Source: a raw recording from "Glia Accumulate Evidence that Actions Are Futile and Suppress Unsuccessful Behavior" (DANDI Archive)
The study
The authors image calcium across the brains of paralysed larval zebrafish in virtual reality to ask how the brain detects that actions are failing and switches between active and passive behaviour. Tail electrodes record fictive swims. In closed loop, swims push the grating backward; in open loop, this feedback is withheld.

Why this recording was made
It is one of many fish imaged for neurons, radial astrocytes (glia) or both. This is fish 20170228-3, 6 days old, with two-colour calcium indicators. Light-sheet view from above, forebrain left, hindbrain right. Top row neurons, bottom row radial astrocytes; left fluorescence, right dF/F against each pixel's 20th percentile in the clip (white = +115% neurons, +225% astrocytes). 128 frames, 0 to 74.57 s, about 0.59 s apart; scale not recorded. Open loop throughout. Grating drifts forward 10.2-12.0, 26.8-41.4 and 56.1-70.7 s, otherwise still. Swim bouts: 3 at 1.3-6.7 s, 1 at 16.8 s, 1 at 22.9 s, 4 at 28.8-33.3 s, 2 at 58.1-61.7 s; strongest at 29.2, 31.6 and 58.1 s. Excerpt placed around a randomly chosen stop in swimming; mean of 3 of 28 planes, pixels binned 6x6, no motion or bleaching correction.

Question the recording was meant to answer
How, where and when does calcium in neurons and radial astrocytes change, if at all, around futile swim attempts and pauses in swimming?

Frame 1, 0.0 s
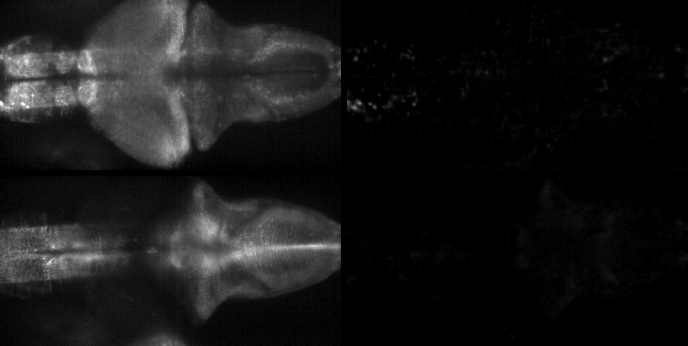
This larval brain couples two cell networks: neurons, which sense motion and command swimming, and radial astrocytes, whose cell bodies line the ventricle and midline and whose processes reach out through the hindbrain neuropil. The neuronal indicator outlines the forebrain, broad optic tectum, cerebellum and hindbrain. The glial indicator is strong in the hindbrain, where a bright midline and fine transverse striations fit that radial architecture, but weak over the tectum.

Normally, forward visual drift drives swimming, and the resulting backward flow tells the fish that its swims worked. Open loop removes that confirmation, so each fictive swim is futile. In earlier zebrafish work, noradrenergic neurons responded to such failure and drove astrocytic calcium, which helped suppress swimming. This excerpt can show how the two calcium signals line up with attempts and pauses, though not which causes which.

At this moment the grating is still and the first bout is 1.3 s away. Scattered forebrain cells are active, with only sparse, weak hindbrain neuronal signal. The astrocytes are near their baseline: a faint, diffuse elevation covers the hindbrain and cerebellum, with no wave or focus. That could be the tail of an earlier event or slight uncorrected bleaching, so there is no sign yet of a coordinated glial response.

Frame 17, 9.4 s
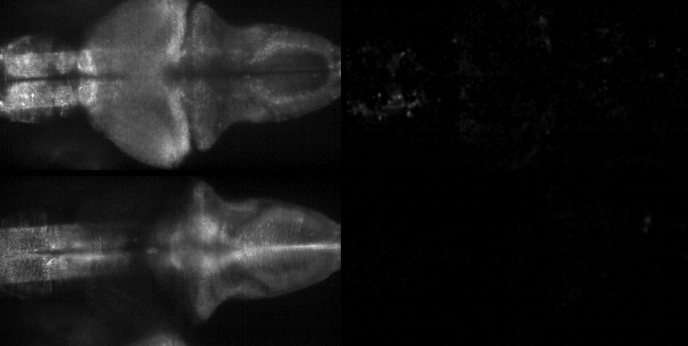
Three spontaneous bouts, made while the grating was still, drew only brief, patchy neuronal activity and no coordinated astrocytic response. Lateral hindbrain neurons on both sides, more strongly on one, brighten weakly around 1.2-1.8 s and again at 5.9-6.5 s, close to the first and last bouts, and fade by 7.6 s; diffuse tectal patches flicker too, and cerebellar signal rises only marginally. This fits swim-related activity, though frame sampling is too coarse to say whether it leads or follows each bout. Forebrain neurons stay active throughout, with the active cells shifting and a more diffuse, probably neuropil, signal by the end; this looks like ongoing activity rather than a swim response.

The astrocytes' faint hindbrain and cerebellar elevation drains away across the bouts and is nearly gone by 7.6 s. Its regional, rapid loss favours the tail of an earlier glial event over bleaching. One small lateral focus in the caudal hindbrain emerges from about 4.7 s and persists, probably a local event in one or a few glial cells. So these few attempts did not visibly recruit the glial network.

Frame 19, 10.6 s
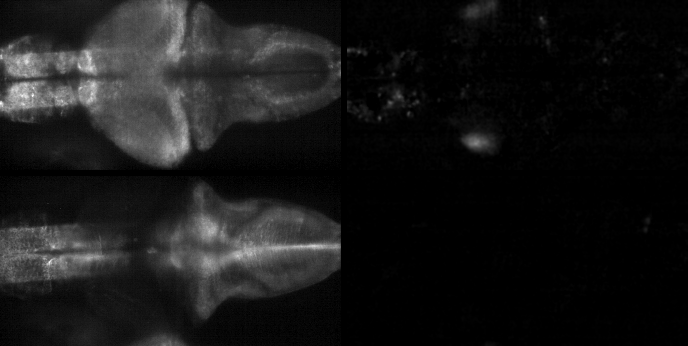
The visual system has detected the grating's movement: neurons in both tectal lobes light up within about half a second of drift onset at 10.2 s. At 10.0 s the tectum shows only faint flicker; by 10.6 s each lobe has a smooth, compact patch toward its lateral edge. The lack of distinct cell bodies suggests tectal neuropil, where retinal axons meet tectal dendrites. The lateral position would suit a grating seen from below, since other work maps the lower visual field to lateral tectum. The response could reflect motion itself or the sudden local contrast change at onset. One patch is weaker and cut off by the field edge, so the two sides cannot be compared.

No swim accompanies this, and hindbrain neurons show no comparable rise, so the signal is probably sensory rather than motor. Forebrain activity continues. The astrocytes stay quiet, with their caudal focus fading slightly: half a second of visual drift alone has not engaged them.

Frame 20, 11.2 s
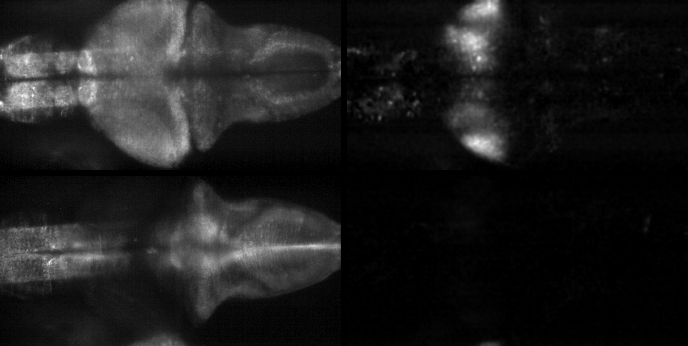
The visual response has grown from two lateral tectal patches into a broad band across the middle of both lobes, about 1 s into the drift. The lateral neuropil brightens and extends slightly caudally, while new activity fills the more medial tectum, more strongly in one lobe. Resolvable spots near the midline there look like cell bodies, probably tectal neurons now firing on retinal input. Successive grating edges recruiting more of the visual map, or slow indicator accumulation, could explain the spread; the side difference may be stimulus-related or may reflect imaging depth.

Motor circuits are not clearly engaged: there is no swim, and hindbrain and cerebellar neurons show only faint flecks. Forebrain activity continues, weaker in places.

Hindbrain astrocytes remain quiet. A glial-channel patch does appear at the lateral tectal edge, with a very faint tectal haze, but it tracks the neuronal flare closely enough that spectral bleed-through is a serious alternative to a local glial response.

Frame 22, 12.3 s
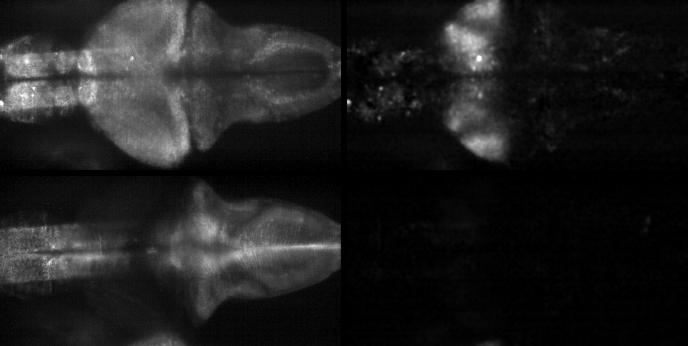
The tectum is shifting from an onset response to a more distributed pattern as the 1.8 s of drift ends at 12.0 s. In the fully visible lobe, the lateral neuropil that responded first has dimmed a little, while a second patch near the rostrolateral margin brightened by 11.7 s and persists. Adaptation to continued motion, with later recruitment of other parts of the visual map, could explain this. One medial tectal neuron, already active at 11.2 s, brightens further and stays bright. The tectal signal outlasting the drift by 0.3 s cannot show continued firing, because calcium indicators decay slowly.

Cerebellar and hindbrain neurons gain faint activity on both sides, clearest from 11.7 s, including a small pair of medullary flecks, one on each side. With no bout following, this is probably visual drive below swim threshold. In other larvae, some dorsocaudal hindbrain neurons integrate visual flow over time (PMC12889612), a possible role for such flecks.

Astrocytes remain uninvolved: the caudal focus is little changed, and the signal at the tectal edge dims slightly. Brief visual motion without swimming has not recruited hindbrain glia.

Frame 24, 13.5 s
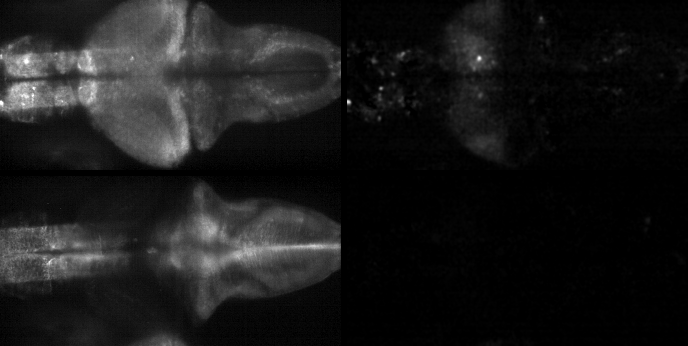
The tectum relaxes now that the grating has stopped: visual drive has ended, and calcium is being cleared faster than spikes replenish it. The diffuse neuropil signal fades steadily in both lobes, clearly weaker at 12.9 s and only a faint haze by 13.5 s, with the lateral patch lingering longest in the fully visible lobe. A decline this quick, with no renewed rise, suggests the response was tied to the motion, although indicator kinetics hide exactly when firing stopped. The bright medial tectal neuron outlasts the neuropil, fading more slowly; it may keep firing after motion ends, or simply began from a higher calcium level that clears slowly.

Scattered forebrain activity persists. Hindbrain neurons keep only faint flecks, but the paired medullary ones barely dim while the tectum loses most of its signal, so the brief drift may leave a short sensory trace there without any visible motor build-up.

Astrocytes remain quiet, with the small caudal focus still faintly present. The glial-channel patch at the tectal edge vanishes in step with the neurons, strengthening the bleed-through explanation without excluding a fast local glial response.

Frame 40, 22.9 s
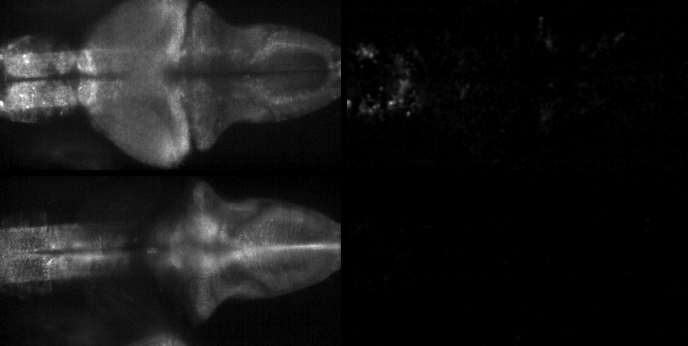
With the grating still, the tectum finishes clearing its visual response and then produces brief activity of its own. The drift-evoked haze is nearly gone by 18.2 s. The bright medial neuron fades steadily with it, favouring slow calcium clearance over continued firing. At 15.3 s a compact patch flares near the rostrolateral margin of the fully visible lobe, but is almost gone by 16.4 s. A weaker one appears in the other lobe at 20.0 s. Neither coincides with drift or a bout, so these are probably spontaneous tectal assemblies, though unrecorded visual input is possible.

After the single bout at 16.8 s, lateral cerebellar and hindbrain neurons show slightly more patchy signal at 18.2 s, consistent with weak motor-related activity. Forebrain activity shifts caudally and becomes partly diffuse, suggesting neuropil.

Astrocytes do not respond in the six seconds after that bout, and their caudal focus dwindles almost to nothing. The 22.9 s bout is too recent to judge.

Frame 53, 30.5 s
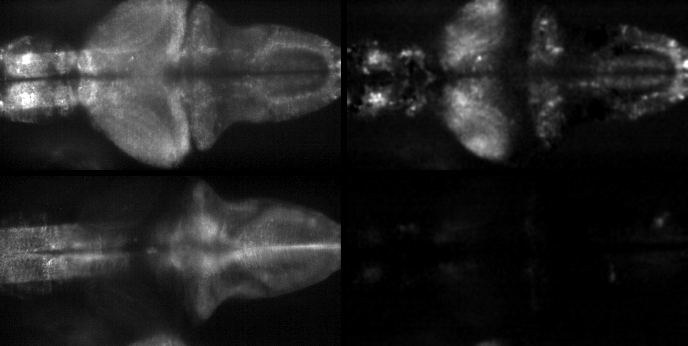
Sustained drift has now driven the sensorimotor system into vigorous, futile swimming. The tectum barely responds at 27.0 s, just after onset, but by 28.2 s both lobes have bright lateral neuropil. The medial tectal neuron brightens again by then, supporting motion sensitivity. By 30.5 s activity fills much of both lobes, though the lateral patch is less dominant.

Motor regions follow. Cerebellar neurons gain signal from 28.2 s and are bright by 29.4 s, just after the strong 29.2 s bout. By 30.5 s hindbrain neurons are active bilaterally, with longitudinal bands near the midline and strong signal toward the spinal cord. This far exceeds the earlier bouts, fitting stronger motor output. Forebrain neurons join on both sides, their signal more than doubling between 28.8 and 30.5 s; coming with the strong bout, this may be arousal or feedback about swimming rather than vision alone. Brain movement is far too small to explain these rises.

Astrocytes have not clearly responded. Two caudal hindbrain foci, one on each side, were visible before the bouts, so swimming did not start them. The other faint glial-channel traces, including two hindbrain bands flanking the midline, mirror active neurons and are probably bleed-through.

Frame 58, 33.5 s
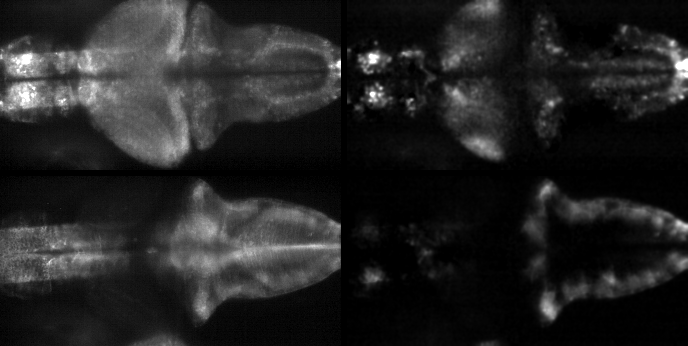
The hindbrain's radial astrocytes now respond as a network, about 2.5-3 s after the first strong futile bout and while the swim series is finishing. At 31.1 s they are still nearly quiet. Weak signal appears at the lateral margins by 31.7 s, then both sides, including the lateral cerebellar region, rise nearly together and steeply to 33.5 s. The two caudal foci are engulfed, but the near-simultaneous rise argues against a wave spreading only from them. The calcium sits in the lateral rim, probably the astrocytes' distal processes, while the midline, where their cell bodies lie, stays dark.

Neurons show no matching rim or surge, so bleed-through cannot explain this. The delay fits accumulated noradrenergic drive acting through α1-adrenergic receptors, as in earlier work (PMC12265949), but strong motor activity alone is possible. Hindbrain neurons remain active and forebrain neurons peak around 31.7 s; the tectum dims despite continuing drift, probably adapting.

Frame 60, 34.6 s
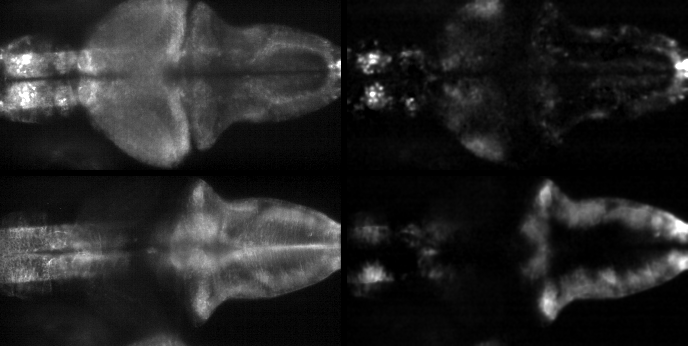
The hindbrain separates into opposite trends as swimming stops: motor-related neuronal calcium falls while radial astrocyte calcium keeps building. The last bout was at 33.3 s, and by 34.6 s the cerebellar neurons and the longitudinal bands beside the hindbrain midline have lost about half or more of their signal, although neurons near the spinal cord stay bright. The grating is still drifting, so the drop fits reduced motor drive rather than lost visual drive. The tectum also keeps fading, consistent with adaptation.

Another neuronal group turns on instead. A lateral hindbrain patch on each side, dim during the strong bouts, brightens in the first frames after the last one, at 34.1-34.6 s. Activity that appears just as swimming ends suits a swim-suppressing population, though a rebound after swimming is possible.

The astrocytes' lateral rim brightens and thickens inward on both sides, most strongly at the caudal end, and the two rostral patches begin to join across the midline. Calcium is probably accumulating by release from internal stores and recruiting more of each process, while the central hindbrain stays dark. This timing fits astrocytes helping to hold swimming off, but cannot prove it. A diffuse forebrain glial patch grows while forebrain neurons dim, so bleed-through is unlikely there.

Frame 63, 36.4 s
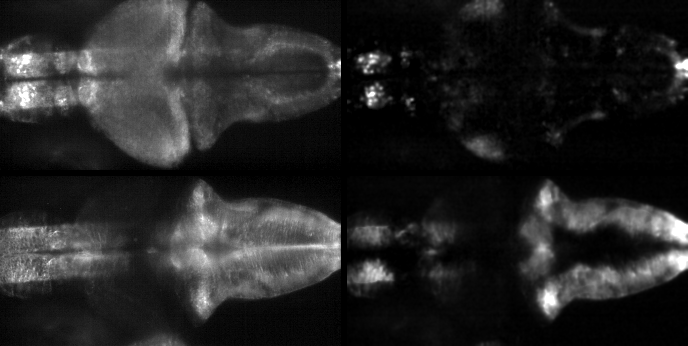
The radial astrocyte response is now moving inward, from the distal processes toward the midline cell bodies, while the fish stays passive under continuing drift. The lateral rim widens on both sides frame by frame and the dark central hindbrain narrows, more slowly than the initial rise. The rim's inner edge shows fine transverse striations, fitting calcium advancing along individual processes, and the rostral patches now meet at the midline. Store release propagating within each cell is likely, though proximal parts may simply respond later; mouse hippocampal astrocytes can carry calcium from distal processes to the soma after salient events (PMC11089000). Forebrain glia also brighten, and bilateral patches grow at the rostral tectal border without a neuronal counterpart, so bleed-through cannot explain them.

Neuronal activity near the hindbrain midline and in most of the tectum fades further, leaving the lateral tectal patches. The lateral hindbrain patches now extend as a thin curved band on each side, reaching toward the cerebellum. In earlier work, GABAergic neurons of the lateral medulla were activated by astroglia and suppressed swimming (PMC12265949); place and timing fit, but cannot identify these cells. A pair of small medullary clusters, one on each side, also begins to brighten by 36.4 s.

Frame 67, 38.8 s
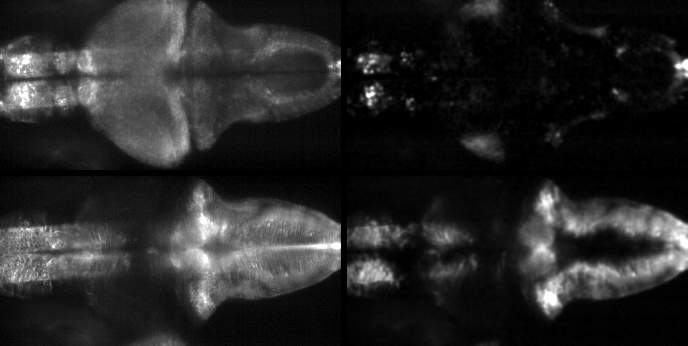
The radial astrocyte response has passed its fast phase and is now redistributing within the cells, still moving inward while its oldest parts begin to recover. Calcium creeps further along the striated processes toward the midline and the two sides merge at the caudal end, leaving a narrow dark slit. Meanwhile the outer hindbrain margin dims and the intense caudal ends soften, so the brightest zone in much of the hindbrain now lies nearer the inner edge; the lateral cerebellar patches are still near their peak. Distal stores probably release first and are already clearing, although proximal parts with slower kinetics would look similar.

Glia at the rostral tectal border keep rising on both sides, with visible striations and spread caudally, seconds behind the hindbrain; this suggests later or weaker recruitment.

No bout occurs despite continuing drift. The lateral hindbrain neuronal bands persist, one beginning to weaken, and the paired medullary clusters climb steadily. Continued neuronal activity during passivity is therefore selective. Clusters that ramp under unbroken drift could be storing visual motion as easily as marking the passive state, and their role remains unknown.

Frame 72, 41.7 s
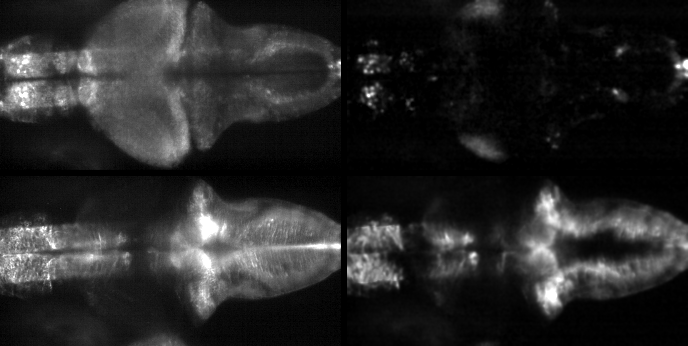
The hindbrain's radial astrocytes are moving into recovery while glia further forward are still rising. The rim dims, most clearly at the caudal end and outer margin, leaving the striated inner edge relatively bright. The dark central slit still narrows, but only slightly, so inward spread has slowed short of the midline, where cell bodies either respond little or start from high resting fluorescence that mutes dF/F. Calcium removal probably now outpaces store release in distal processes.

Forebrain glia fill out on both sides up to a sharp caudal border, and a bright focus forms beside the midline at the caudal end of each rostral tectal patch. Such staggered timing suggests regional differences in drive or sensitivity rather than one brain-wide clock.

The fish stays passive. One lateral hindbrain neuronal band weakens gradually from before 39 s, while the other holds until about 40.5 s and drops around the end of drift at 41.4 s, so loss of visual motion may explain part of the decline but not all of it. The paired medullary clusters reach their highest level, having climbed for as long as the drift ran without swimming. The lateral tectum remains bright, but motion ended too recently to show decay.

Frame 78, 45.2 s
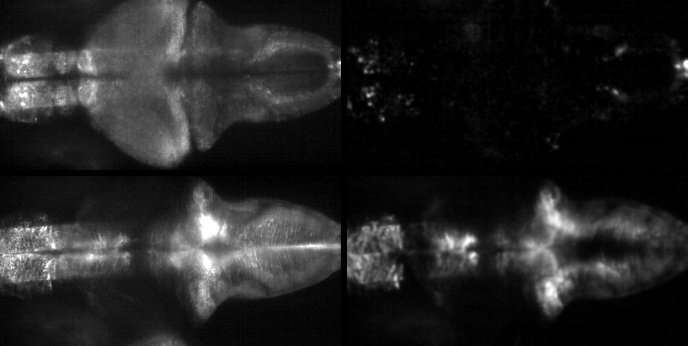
The tectum and the radial astrocytes now recover on very different timescales. With motion gone since 41.4 s, the lateral tectal neuropil is faint by 42.9 s and essentially dark by 43.5 s, confirming that its late signal depended on ongoing visual drive. The paired medullary clusters stop rising and begin a slow decline, as do neurons near the spinal cord. Both long outlast the tectal signal, so they either keep firing without motion or clear calcium unusually slowly; a slow leak after drift would also suit neurons that store visual motion.

Hindbrain astrocyte calcium falls gradually, most at the caudal end and outer rim, while the inner striated zone and the lateral cerebellar patches hold on longest. Slow clearance, perhaps with lingering store release, would let the glial signal outlast the last bout by about 12 s. Faint signal still creeps into the caudal part of the dark core, shortening it. Glia in the forebrain and rostral tectum stay high, the latter filling in slightly near the midline, consistent with their later recruitment.

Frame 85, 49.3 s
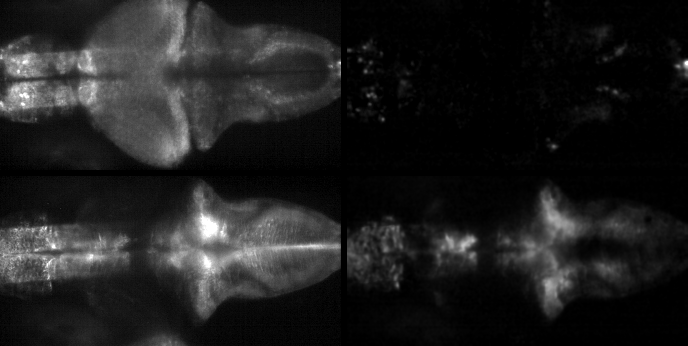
The radial astrocytes are now recovering across the whole brain, probably as calcium pumps outpace the remaining store release. The hindbrain rim and lateral cerebellar patches keep dimming, and the forebrain glia, which had stayed high, now fade clearly too. The rostral tectal glia fall more slowly and remain among the brightest, though one of their paired midline foci fades faster than its partner. Regions recruited late therefore do not share one rate of recovery. The dark hindbrain core also loses contrast, mostly because its surroundings dim, so further inward spread is hard to claim.

Neurons do not simply go silent. Diffuse patches emerge in the lateral hindbrain on both sides at 48.7 s and strengthen by 49.3 s, with no drift or bout. Their smooth look suggests neuropil, and their symmetry suggests shared input. They lie at the caudal ends of the earlier lateral bands, and lateral medullary neurons in other larvae oscillate spontaneously (PMC12889612), so they could be the same population cycling without producing a swim. The small medullary clusters are still visible but down to about half their peak, so their signal outlasts swimming and visual motion while steadily running down.

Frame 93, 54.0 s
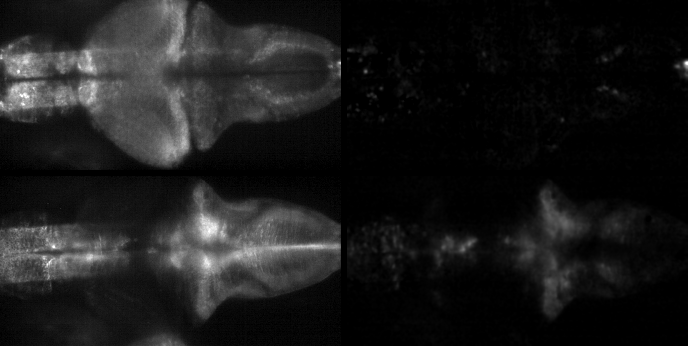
The radial astrocytes continue back toward baseline, and recovery is clearly regional. The caudal hindbrain has nearly cleared and the forebrain glia shrink to sparse spots, while the rostral tectal response contracts to a small streak beside the midline. The lateral cerebellar patches fade slowest, taking about 10 s to halve against 6-8 s in the forebrain and rostral tectum, although they rose early with the hindbrain. Order of recruitment therefore does not set speed of recovery; peak calcium, local clearance or lingering drive probably matter more.

The diffuse lateral hindbrain neuronal patches weaken by 51.1 s and are gone by 52.3 s. This brief, symmetric event, without a bout or visual motion, fits spontaneous network activity, and it caused no visible renewed glial rise. The paired medullary clusters continue the decline they began when the drift ended, running alongside the glia, and neurons near the spinal cord have fallen to about a fifth of their peak though still visible. With the grating still since 41.4 s, the absence of swimming here cannot be credited to astrocytes; visual drive is missing too.

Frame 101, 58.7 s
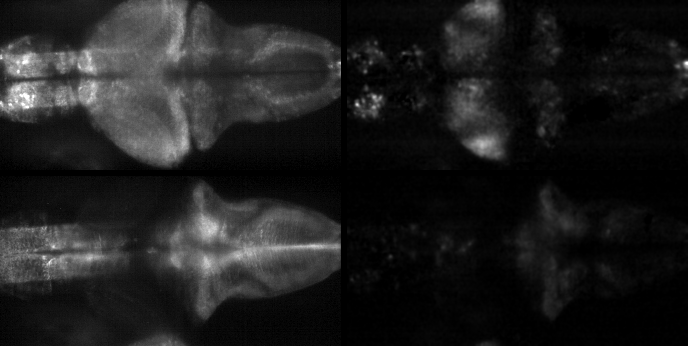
Returning visual motion restarts the loop from vision to action while the radial astrocytes are almost back at baseline. The tectum is still dark at 56.4 s, 0.3 s into the drift. By 57.0 s its lateral neuropil and a rostrolateral patch light up in both lobes, and activity then fills the medial tectum by 58.1-58.7 s. The paired medullary clusters also regain signal by 57.5-58.1 s, before any bout and with glial calcium still falling, so drift alone can drive them. The cerebellum gains faint signal before or around the strong 58.1 s bout and brightens bilaterally by 58.7 s, consistent with premotor build-up followed by motor-related activity. Hindbrain neurons are only beginning to brighten.

A forebrain cluster on one side starts brightening by 56.4 s, ahead of the tectum, then strengthens; it may be spontaneous activity that merely coincides with drift onset.

Glia keep fading, leaving mainly weak lateral cerebellar patches. Swimming's return fits release from glial suppression, but restored visual drive alone could explain it: the first bout follows drift onset by about 2 s, as in the previous drift. No new glial rise appears, though 0.6 s is shorter than the earlier delay.

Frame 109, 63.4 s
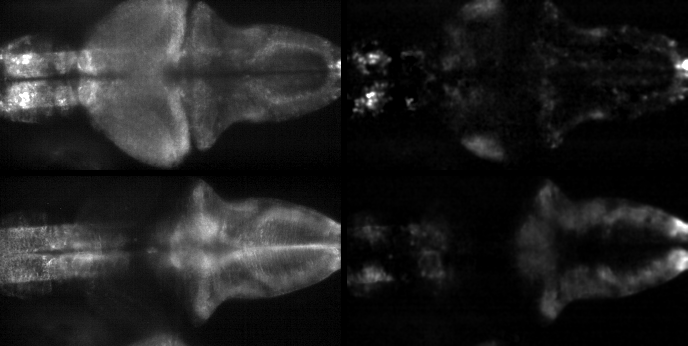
The radial astrocytes respond again to futile swimming under drift, just as motor activity collapses. After the strong 58.1 s bout, paired hindbrain neuronal bands and the cerebellum brighten, peaking around 60.5-61.1 s. A faint glial rim emerges by 61.1-61.7 s, about 3 s after that bout, then rises steeply on both sides by 62.8 s. This repeats the earlier delay and the order, with lateral processes first and the midline dark, and is strongest caudally; but the lateral cerebellar glia, among the strongest responders the first time, now lag and rise only modestly. Because the rise starts around or before the last bout at 61.7 s, the first strong bout probably did much of the recruiting. Strong effort or visual mismatch, rather than bout number, may explain why three still-grating bouts failed.

By 62.8-63.4 s the cerebellar and midline neuronal signals fade, while curved lateral hindbrain bands appear on both sides, again straight after the last bout. Their return alongside the glial rise and the pause supports a link with passivity onset, possibly astrocyte-driven GABAergic neurons, although order cannot prove cause. The tectum retreats to its lateral patches despite continuing drift. Forebrain glia rise after neurons there were already bright, making bleed-through unlikely.

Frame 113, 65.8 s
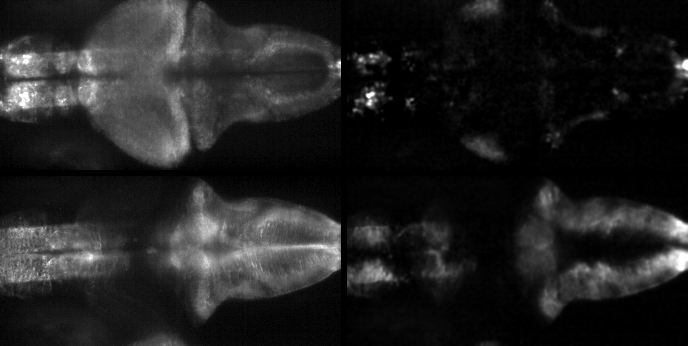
The radial astrocytes enter their second inward phase while the fish stays passive under continuing drift, with no bout since 61.7 s. Both lateral arms of hindbrain glia brighten and thicken toward the midline, more gradually than in the initial rise. Striated inner edges again fit calcium moving along individual processes, or proximal parts responding later. The central core stays dark and the caudal ends remain strongest. Forebrain glia brighten too, and at the rostral tectal border fine, branching lines emerge by 64.6-65.8 s with no matching neuronal pattern, probably individual glial processes.

Neuronal activity narrows to a similar set as in the first pause. General hindbrain and medial tectal activity fades, while the curved lateral hindbrain bands persist and the lateral tectum stays driven by motion. The paired medullary clusters reappear around 64.6 s and strengthen, again a few seconds after the glial rise. The repeat does not tie them to the glia-high state, because it is again a stretch of drift without swimming: neurons summing visual motion, or a slow after-effect of effort, would look the same, and drift alone raised them weakly before.

